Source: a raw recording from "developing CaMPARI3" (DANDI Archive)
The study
CaMPARI is a fluorescent calcium sensor that violet light converts permanently from green to red while calcium is high. Its fluorescence also dims reversibly on binding calcium, so it can follow activity live, with the opposite sign to GCaMP. To develop CaMPARI3, the authors expressed CaMPARI1 and candidate variants in mice with viral vectors and compared them by two-photon imaging of living visual cortex.

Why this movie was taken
It is one of many such recordings. Mouse phpV9-3 expresses CaMPARI1 variant 9 from a PHP.N-capsid virus injected retro-orbitally; it was imaged at 950 nm, about 100 µm deep, during visual stimulation (type and timing not stored). Left: fluorescence (active neurons should darken). Right: same area, fall below each pixel's 85th percentile in this clip, in noise units, 1 (black) to 10 (white); a calcium rise would light up. Clip 0 to 59.6 s, 0.4 s per frame (12 raw frames averaged), smoothed in time and space. It is a 172x172 px crop of a 512x512 field; crop and excerpt were chosen using the authors' traces, so not a random sample. No motion or bleaching correction; faint flickering mottle is noise, and movement, bleaching, stray light or vessel shadows can also show. Scale not recorded; the picture may be rotated or mirrored.

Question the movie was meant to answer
Does the sensor's fluorescence change during visual stimulation, and if so where, when and how strongly?

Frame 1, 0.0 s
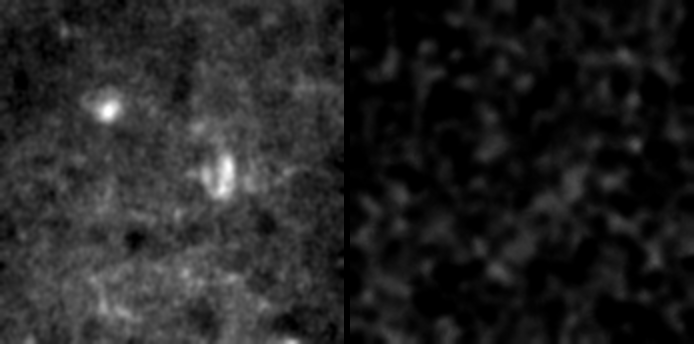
The tissue is superficial visual cortex, probably the layer 1/2 border or upper layer 2/3 at this depth, where neuronal cell bodies sit in a felt of dendrites and axons. When visual input drives a neuron to spike, voltage-gated channels let calcium in, and pumps and exchangers clear it over the following fractions of a second to seconds. Calcium-bound CaMPARI dims reversibly, so a responding cell should darken and then recover. The experiment asks whether variant 9 reports this in living cortex.

Expression looks sparse or uneven: two cell-sized structures stand out from dim, grainy neuropil, and another is cut off at the border of the field. The elongated one has bright flanks around a darker strip, perhaps cytoplasm around a sensor-poor nucleus. Their brightness could reflect high expression, low resting calcium or accumulated protein, and one frame cannot separate these. Small dark gaps in the neuropil are probably unlabelled cell bodies or vessels.

The tissue is probably not at its quietest. Weak, patchy signal is spread over much of the map, so many places sit somewhat below their brighter level. One patch overlaps the elongated cell, but similar patches lie elsewhere, so I would not call it that cell's calcium rise. Whether the tissue is dimming or recovering, and whether a stimulus is on, one frame cannot tell.

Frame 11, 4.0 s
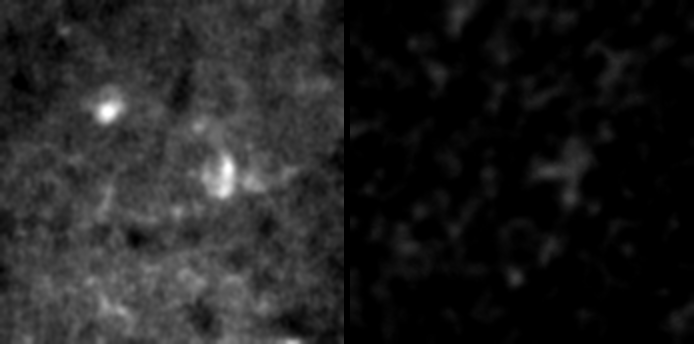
The tissue brightens to a quiet state and then starts a shared dimming, so calcium is probably low near 2.4 s and rising in many structures by 4.0 s. Average fluorescence climbs about 8% from 0.0 to 2.4 s, then loses about 6% by 4.0 s. The map shows little of this because it marks only clear falls below each place's usual bright level, and it stays blank from 1.2 to 2.8 s.

The elongated cell crosses that level first: weak signal appears over it at 3.2 s and by 4.0 s covers its body and reaches to one side, perhaps along a process. However, its fluorescence falls by about the same proportion as the neuropil, and the bright round cell loses at least as much from its own peak although the map does not mark it. The early fall therefore does not single out one neuron.

If it is calcium, many axons, dendrites and both cells are taking it in together, as synchronous synaptic input would cause. A loss of light or a slight movement of the tissue could look similar at this stage.

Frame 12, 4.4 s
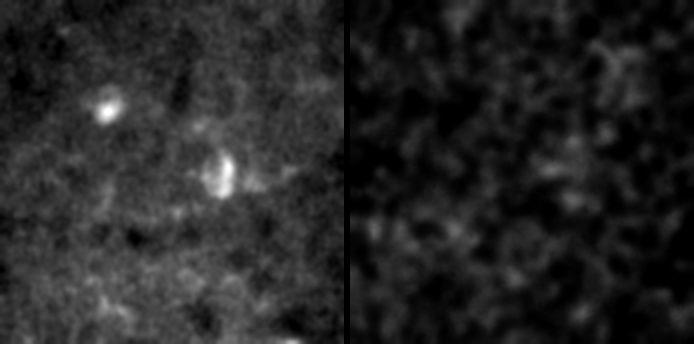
The cortex dims as a whole, so this looks like a shared event rather than one neuron firing. Within 0.4 s, weak signal spreads through most of the map, and average fluorescence is now about 9% below its level at 2.4 s. Over the elongated cell the signal breaks into patches only a little stronger than their surroundings, so a small calcium rise there cannot be separated from the shared fall.

If the dimming is calcium, many axons and dendrites are probably active together, as visual drive can cause in cortex; their processes are too fine to resolve, so they would sum to a diffuse fall. In mouse visual cortex, neuropil does respond strongly and reliably to moving gratings (PMC5519560).

The bright round cell has also lost about 9% from its peak, although the map hardly marks it, so it offers no argument against a loss of light. A faint structure beside the elongated cell has lost more, about 15%, which a uniform change of light would not readily produce. Slight tissue movement in depth remains possible, and only persistence, recovery or repetition can separate these.

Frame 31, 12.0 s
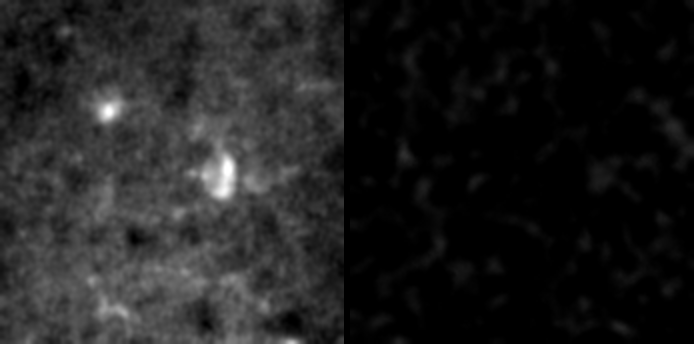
The cortex passes through a shared, reversible dimming, within which at least two cell-sized structures probably carry their own calcium rises. The neuropil is darkest at 4.8 s, about 10% below its early level, and returns most of the way by 8.0 s. A faint structure beside the elongated cell, perhaps a weakly expressing soma or process, falls by about a quarter to 5.6 s. It stands out from 5.2 to 7.2 s, keeps only a trace at 8.0 s and is blank by 9.6 s, as expected if calcium entered during spiking and was then pumped out. A patch of neuropil near the field's border does the same from 5.6 to 6.8 s.

The round cell keeps darkening after the neuropil has begun to recover. It is lowest at 6.8 s, at least 19% below its early peak, then brightens within about a second. That separate timing points to its own calcium load rather than to a loss of light. It also dims briefly near 11.2 s, more weakly.

The elongated cell shows no comparable fall of its own, so the sideways signal at 4.0 s may have belonged partly to its neighbour. At 12.0 s the neighbour's signal faintly reappears.

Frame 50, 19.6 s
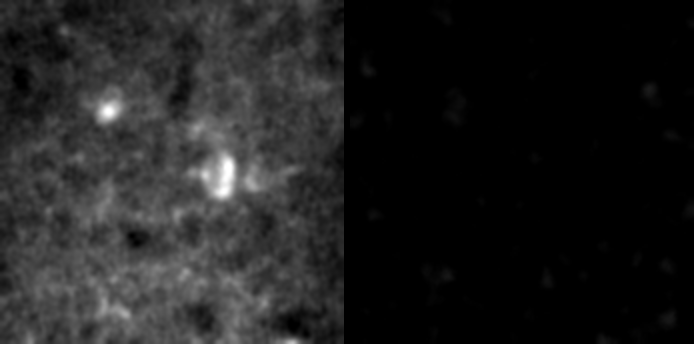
The faint neighbour of the elongated cell probably has a second calcium rise, riding on another brief shared dimming of the neuropil. Both build from 12.4 s and are strongest at 12.8 s, about 8 s after the first shared peak. The neighbour is the strongest compact patch at 12.8 to 13.2 s, fades by 14.4 s, keeps a weak signal to about 15.2 s and is absent at 16.0 s, a course consistent with a short burst of spiking followed by calcium clearance. The trace at 12.0 s was probably the start of this response. Repetition at one structure favours real activity over noise, although a recurring focus shift could also hit the same edge twice.

The elongated cell again shows no distinct response. The round cell is quiet through the neuropil's dimming, then darkens weakly at 18.4 to 19.2 s while the neuropil is only slightly dim and the neighbour does not stand out. That signal is small and may be a few spikes. The neighbour and the round cell are therefore active at different times, so one change of light cannot explain both.

By 19.6 s the map is nearly blank, although average fluorescence is about 4% below its level at 2.4 s, so slight bleaching or drift is possible.

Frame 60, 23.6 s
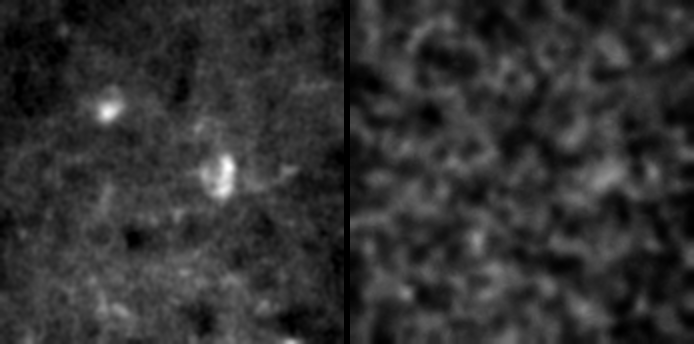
The cortex dims together a third time from 20.4 s, again about 8 s after the last such fall, which suggests that something regular, perhaps the visual stimulus, paces these events. The faint neighbour of the elongated cell probably has a third calcium rise with it. Its signal is already somewhat above the neuropil's at 20.8 s. As the neuropil largely recovers at 21.6 s the neighbour stays dim, and it is the clearest compact patch at 22.4 and 22.8 s. That persistence argues against a uniform loss of light as the cause. The neighbour's brightest spot fades while the thin process beyond it stays visible, so calcium may be rising mainly in the soma or a thick dendrite, or the focus may have shifted slightly at its edge.

By 23.6 s the whole field dims again, about as far as in the first episode, and the neighbour lies above it. This fall does not fit the 8 s spacing, so it may be spontaneous or linked to a different part of the stimulus. Many axons and dendrites may be active together. The elongated cell's flanks also look subtly different, so a small depth shift could contribute. Recovery has not yet begun.

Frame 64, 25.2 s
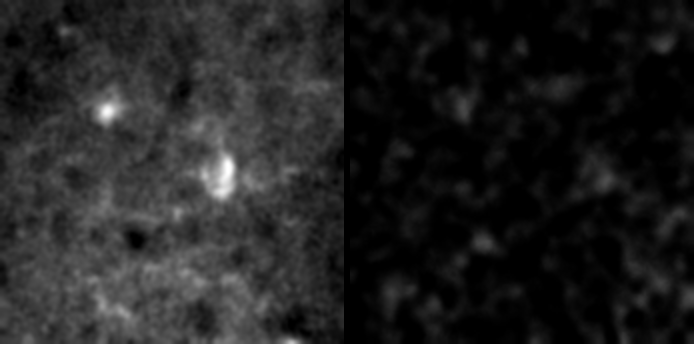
The tissue goes through its strongest shared dimming so far, then recovers quickly, and two cells outlast it. The neuropil is darkest at about 24.0 s, recovers sharply by 24.8 s and is close to its earlier level by 25.2 s. The faint neighbour of the elongated cell is strongest at 24.0 to 24.4 s, still clear at 24.8 s and weaker but present at 25.2 s. That lag fits its own calcium load, which takes longer to clear.

The round cell also darkens, by about 11% between 23.2 and 24.4 s. It is darkest 0.4 s after the neuropil and, like the neighbour, is still above its surroundings at 25.2 s. A few spikes in both cells would explain this better than a common loss of light, which should end everywhere at once.

Movement could still add to it: a weak signal lingers at an unlabelled dark gap, although such gaps also collect blurred light from the neuropil around them, and the neighbour's thin process changes in distinctness. The tissue does not slide noticeably sideways, so any shift would be in depth. I would therefore hold only loosely to calcium confined to the soma or thick dendrite at 23.6 s. The cause of this bout is unknown.

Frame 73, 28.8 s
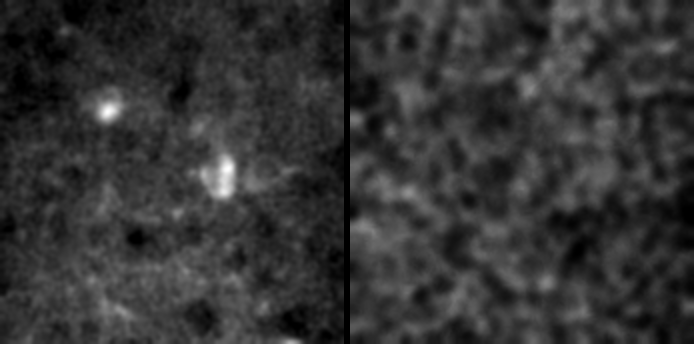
The cortex returns to a quiet state, then enters another abrupt shared dimming at 28.4 s, the fourth fall at about 8 s spacing. Such regular pacing is hard to ascribe to chance movement and suggests repeated stimulus trials. In earlier visual-cortex sensor tests, 4 s of blank display alternated with 4 s of moving grating (PMC4846379), and CaMPARI imaging at this wavelength used 4 s gratings followed by 4 or 8 s of gray (PMC9871923). The timing used here is not stored, so this is an inference.

Before it, the neighbour's leftover signal is largely gone by 25.6 s and the whole map is blank at 26.4 s, so its calcium has probably been cleared to near rest.

From 27.2 to 28.0 s, while the neuropil is still largely quiet, a weak signal sits over the elongated cell rather than its neighbour. A few spikes could explain this. However, the tissue drifts very slightly sideways at the same moment, and a bright cell's edges would reveal that first.

By 28.8 s the neuropil dims almost everywhere and no cell clearly stands out. Synchronous input to many fine processes could do this, and so could a change in light or blood flow tied to the stimulus.

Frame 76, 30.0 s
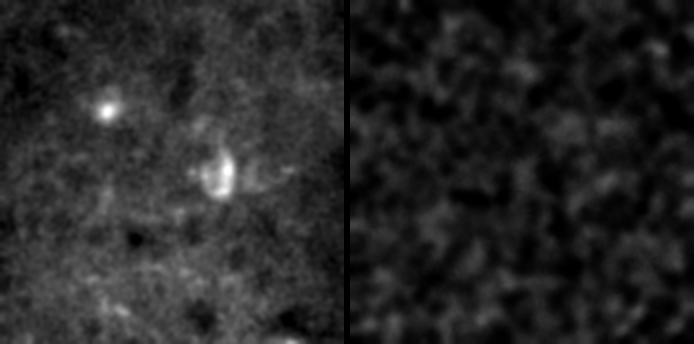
The cortex begins to recover from this shared dimming, and no cell clearly carries a response of its own. The neuropil is darkest at 29.2 s, brightens by 29.6 s and has regained roughly half of its loss by 30.0 s. If calcium caused it, many fine axons and dendrites were briefly active together and are now clearing their loads. The faint neighbour of the elongated cell is slightly above its surroundings from 29.2 to 30.0 s. It dimmed more clearly in the three earlier episodes, so a fourth response is possible but weak.

The neuropil beyond the neighbour dims least, which argues mildly against a uniform light loss, although sparse sensor there could also weaken the signal. The elongated cell changes from two merged flanks to a crescent around a darker interior, and a nearby unlabelled gap changes outline. A small depth shift may therefore accompany the recovery. Fine detail in the rest of the tissue keeps its contrast and position through the dimming, however, so movement is unlikely to be its main cause.

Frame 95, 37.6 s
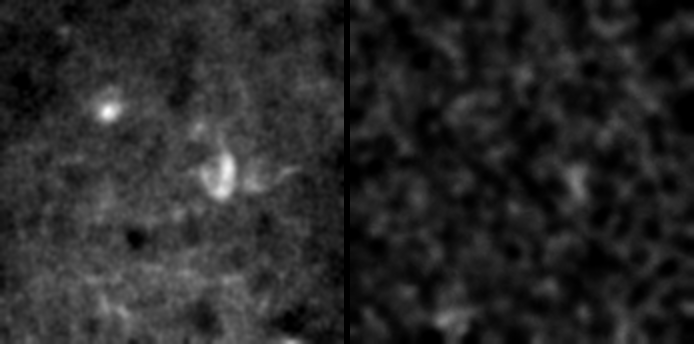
The bright round cell has the clearest calcium rise so far, probably a burst of spikes that opened voltage-gated channels and loaded its soma. Its signal begins faintly at 33.6 s over neuropil that is close to rest, is clear at 34.0 s, reaches the top of the map's range from 34.4 to 35.2 s and is greatest at 34.8 s, when the cell has lost about a fifth of its displayed brightness. The neuropil dims only about 3% meanwhile, and the elongated cell does not dim at all, so light loss or a field-wide depth shift is unlikely. Half of the fall is reversed within about 1 s of the peak; weaker signal is still clear at 36.4 s and nearly lost by 37.6 s, as expected if calcium is pumped out and unbinds from the sensor. The burst starts about 5 s after the last shared fall, so it does not keep their rhythm and may be spontaneous.

The neuropil then dims again at 36.4 to 36.8 s, the fifth fall at about 8 s spacing. The elongated cell darkens with it by about 7% from 36.0 to 37.2 s, more than the neuropil, and remains dim at 37.6 s. This is its clearest sign of a calcium rise so far.

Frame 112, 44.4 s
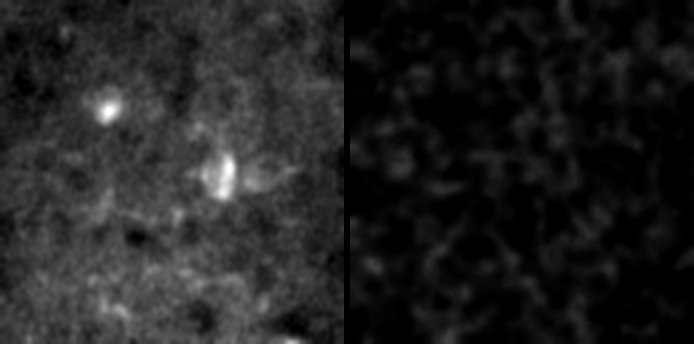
The cortex passes through a weaker, drawn-out bout of activity and then settles, without repeating the round cell's large response. The neuropil stays modestly dim from 36.8 to about 40.8 s. Within it the round cell darkens again by about 5%, strongest at 38.8 to 39.2 s, when it lies clearly above its surroundings, and weakens over the next second. A few more spikes could explain this second, smaller load.

The elongated cell, dim since 36.8 s, is the strongest spot at 40.4 to 40.8 s and brightens by 42.0 s, so it may have had a small, prolonged calcium rise. However, its neighbour's process looks broken at 40.0 to 40.8 s and then becomes distinct again, so a small depth shift may contribute.

A tiny neuropil spot between the two cells persists from 40.0 to 43.2 s as the rest of the map empties, perhaps slow calcium in a dendrite or local drift. The map is near blank from 43.2 to 44.0 s, but average fluorescence there is about 3 to 4% below its level at 2.4 s, so slow bleaching or drift cannot be excluded. At 44.4 s the neuropil is starting to dim again.

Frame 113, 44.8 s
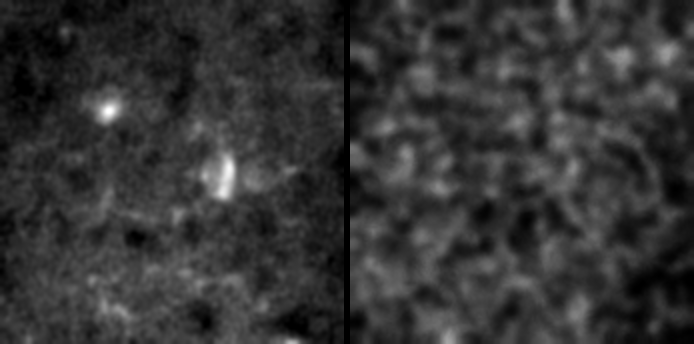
The cortex enters another abrupt shared dimming, the sixth at about 8 s spacing, which again suggests that repeated trials pace it. Between 44.4 and 44.8 s, neuropil that had just begun to dim darkens almost everywhere, and the signal becomes broad but stays below the middle of the map's range. If calcium is the cause, many fine axons and dendrites were recruited together within well under a second, probably by synchronous synaptic input. The speed and breadth would also fit a change in light, and blood flow is a further possibility: moving gratings also lower the fluorescence of calcium-insensitive GFP in this cortex (PMC12119086).

The elongated cell's signal is no stronger than several neuropil patches. Its neighbour does not stand out, and the round cell dims only about as much as its surroundings, nothing like its 34.8 s response. The unlabelled gaps and the neighbour's thin process largely keep their form, so a large shift is unlikely, although a subtle depth change remains possible. One corner of the neuropil dims least, but sparse sensor there could hide a fall. Recovery is not yet visible.

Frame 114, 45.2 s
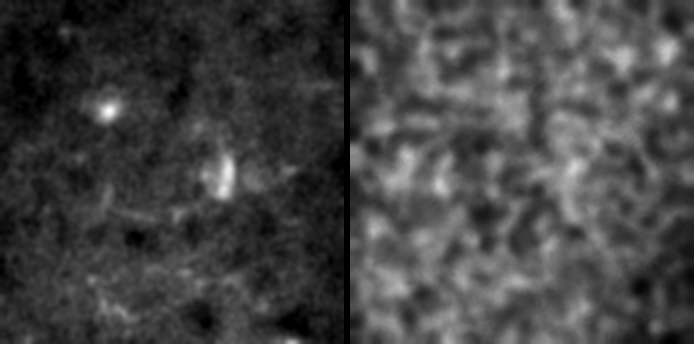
The shared dimming is still building rather than recovering. Over another 0.4 s the neuropil darkens further almost everywhere, reaching the middle of the map's range. If calcium is the cause, many axons and dendrites are still taking it in faster than they clear it, as sustained synchronous input would produce.

The unlabelled gaps darken nearly as much, in noise units, as the tissue around them. They probably collect blurred light from nearby neuropil, so this does not tell calcium from a loss of light. The bright round cell takes part too: it has lost about 11% of its brightness since 44.0 s, in step with the neuropil, so it gives no argument against light loss.

The elongated cell is now among the strongest spots, above the general fall, so a few spikes are likely to have added to it, but a patch of neuropil between it and the round cell is also strong. Its faint neighbour does not stand out. A fine curved process near that patch looks more distinct as its surroundings darken, perhaps through better contrast or a slight depth shift, so movement remains possible.

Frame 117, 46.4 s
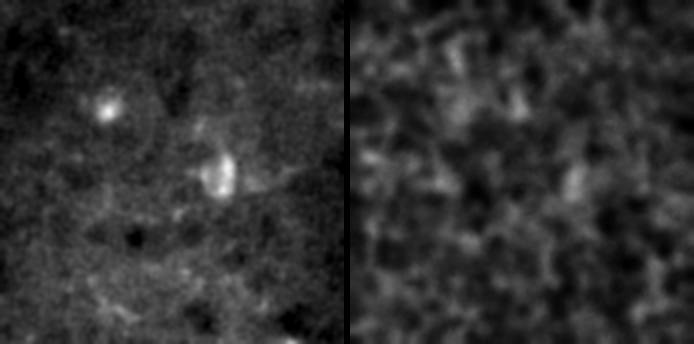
The shared dimming plateaus to 45.6 s and has only begun to reverse by 46.4 s, with two bright cells lying above it. The elongated cell reaches the darkest point it has shown in the clip at 45.6 s, about 12% below its level at 44.0 s. It stays distinct at 46.0 s and still clear at 46.4 s, when the neuropil has regained a little under a third of its loss. A few spikes could explain this, because a soma's calcium load usually clears more slowly than that of fine axons and dendrites. The round cell is darkest a little later, at 46.0 s, about 14% below its level at 44.0 s. Its excess over the neuropil is small, so any burst was weaker than at 34.8 s. The different timing of the two cells would not follow from a common change in light.

Movement is a rival for part of this. As the neuropil begins to recover, the curved process fades, the elongated cell's dominant flank opens into a ring-like outline, and its neighbour's rounded body gives way to a thin process. A lingering patch also lies at the tip of an unlabelled gap. A small depth shift therefore probably accompanies the recovery, but the rest of the tissue keeps its position and fine contrast, so it need not explain the shared dimming.

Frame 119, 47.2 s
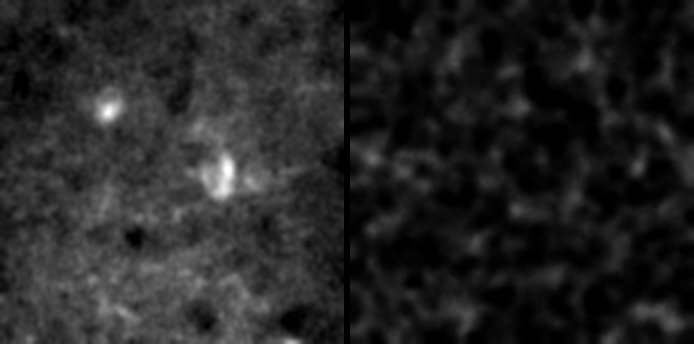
The cortex continues a slow return toward quiet, and the elongated cell loses most of its leftover signal with it. By 47.2 s the neuropil has regained a little over half of its loss and the map has dropped to weak mottle. The elongated cell weakens at 46.8 s and is only a faint, broken trace by 47.2 s. If a few spikes loaded the soma, its calcium is mostly cleared within about two seconds of its peak. The round cell's patch also weakens, so no second burst followed there. This recovery is slower than those at 8.0 or 25.2 s, as a longer or stronger bout of input would produce.

The patch at the tip of the unlabelled gap stays clear at 46.8 s, about as long as the elongated cell's signal, so lingering is not by itself evidence of calcium. Another weak patch persists beside a gap near the field's border, probably from a slight shift of its edge.

The elongated cell's outline again favours one flank, and its neighbour's process looks less distinct, yet the neuropil does not dim again. A change of outline therefore need not bring shared dimming, which makes a depth shift a weaker explanation for that dimming.

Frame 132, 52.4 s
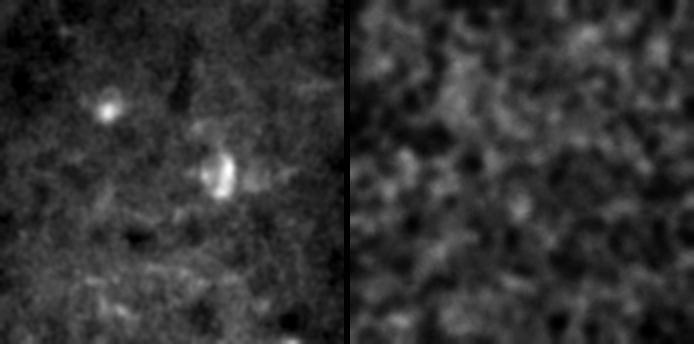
The cortex finishes recovering, spends a few seconds near rest, then enters another abrupt shared dimming, the seventh at about 8 s spacing. Weak mottle fades to a minimum near 49.2 s and stays faint to 51.6 s, so calcium is probably close to resting levels. Average fluorescence even then is about 5% below its level at 2.4 s, so slow bleaching or drift has probably lowered the baseline a little. A fine curved line beside the long unlabelled gap is hinted at by 50.8 s and clearer at 51.6 s. It could be calcium in a dendrite or a shifting vessel border, but it barely exceeds the map's floor.

By 52.4 s most neuropil darkens. The round cell dims within a broader patch, somewhat more than its surroundings but far short of its 34.8 s response, and the elongated cell and its neighbour carry no response of their own. The regular timing favours synchronous, stimulus-driven input to many fine processes. The small round unlabelled gap flattens as the neuropil dims, and the neighbour's outline blurs, neither of which calcium would cause at a gap, so a slight depth shift probably accompanies the event. Recovery is not yet visible.

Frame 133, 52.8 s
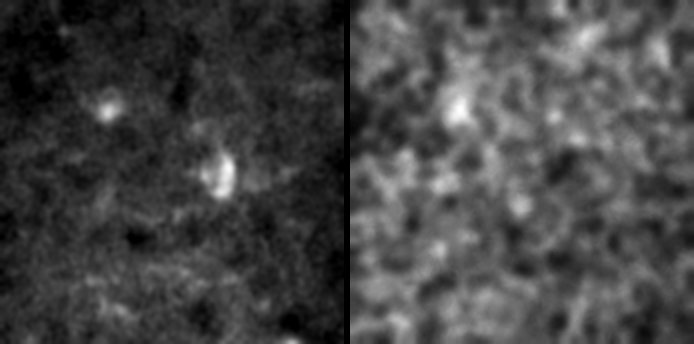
The round cell probably has another calcium rise, riding on a shared dimming that is still building. Within 0.4 s it visibly darkens, and its signal climbs from part of a weak, broad patch to the strongest spot in the field, approaching its 34.8 s response. A burst of spikes that loads the soma would explain this, although the broader patch around the cell may include neuropil activity.

Most neuropil darkens further too, as expected if many axons and dendrites are still taking in calcium. The elongated cell's interior does the opposite, keeping some of the lowest signal in the field. Such a bright cell should report a uniform light loss clearly, so that explanation weakens. However, its dominant flank dims slightly while its interior becomes fuller, and its neighbour fades, so a depth shift remains plausible and could contribute to the round cell's fall. Recovery has not begun, and one frame at this strength cannot yet confirm a burst.

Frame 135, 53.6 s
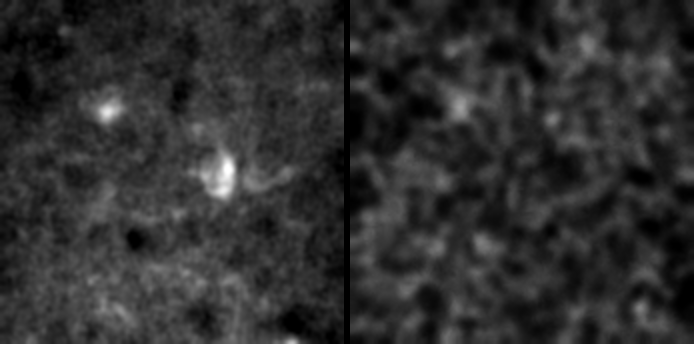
The round cell's probable calcium rise lasts through 53.2 s, then reverses along with the shared dimming. It remains the strongest spot while the neuropil only begins to recover. By 53.6 s it has regained about a third of its loss and still lies clearly above the neuropil, which has regained about half. Three frames at this strength support a burst followed by calcium clearance, but its fall tracks the neuropil more closely than at 34.8 s, so this response is less secure.

The elongated cell falls by only 3 to 4%, about half as much as the neuropil in proportion, which weakens uniform light loss further and suggests it stayed quiet. A compact spot just beyond its end persists to 53.6 s, perhaps slow calcium in a dendrite.

Some movement probably accompanies the recovery: the flattened unlabelled gap becomes round again, and the faint neighbour's curved process sharpens while a weak signal lines its edge. A returning focal plane could therefore explain part of the change at these small structures, but it would not readily make the round cell dim strongly while the elongated one hardly changes.

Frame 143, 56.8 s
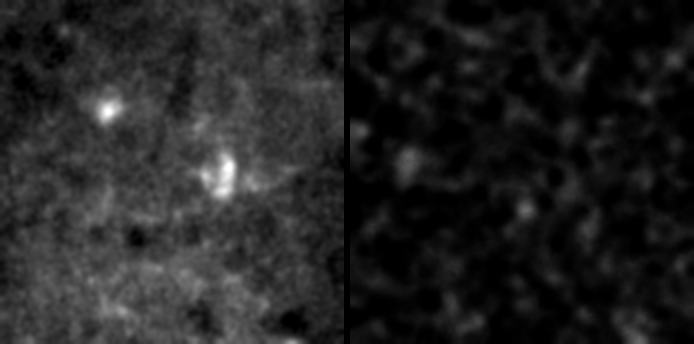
The round cell's probable calcium load is mostly cleared by 54.4 s, when its patch merges into faint mottle. The small spot just beyond the elongated cell is lost by 54.8 s, so if it was a dendrite, its calcium cleared at about the same time as the soma's.

The neuropil then dims again, weakly and broadly, at 54.8 to 55.2 s and brightens gradually to 56.8 s, when only weak mottle remains. Low, shared activity in many fine processes could explain this, perhaps a later phase of the same trial, but the signal stays low in the map and no identified cell clearly stands out. Two neuropil spots persist from 56.4 to 56.8 s, too weakly to call responses.

By 56.8 s the long unlabelled gap has extended, the small round one is less distinct and the neighbour's process has blurred, so the tissue may have shifted slightly in depth. Yet the neuropil is bright again: a change of plane need not dim it, which makes movement a less sufficient explanation for the earlier shared episodes, though not an excluded one.

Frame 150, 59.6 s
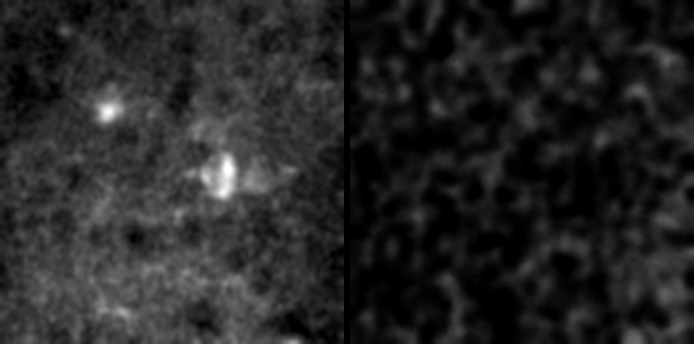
The cortex stays fairly close to rest as the clip ends, with no cell clearly responding. The two weak neuropil spots fade through 57.2 s and are essentially gone by 57.6 s, when the map shows only faint mottle. If they were calcium in fine processes, it was cleared. Faint, broad dimming returns at 58.4 s and subsides. By 59.6 s it rises slightly again, mostly in neuropil toward the edge beyond the neighbour, but stays low in the map, so I would not call a new episode. Average fluorescence at 57.6 s is about 7% below its level at 2.4 s, so the resting level has sunk a little, probably by bleaching or drift.

The elongated cell stays quiet, and the round cell is only slightly dim. The neighbour's body looks fuller from 58.4 s while the long unlabelled gap becomes less distinct by the end, so a small depth shift is likelier than a calcium change there.

Over the minute, the round cell's response at 34.8 s is the best evidence that variant 9 reports activity in one neuron. The shared dimmings recur about every 8 s, seven times, so they are probably driven by repeated visual trials, although the stimulus times are not stored and blood flow or light could contribute.

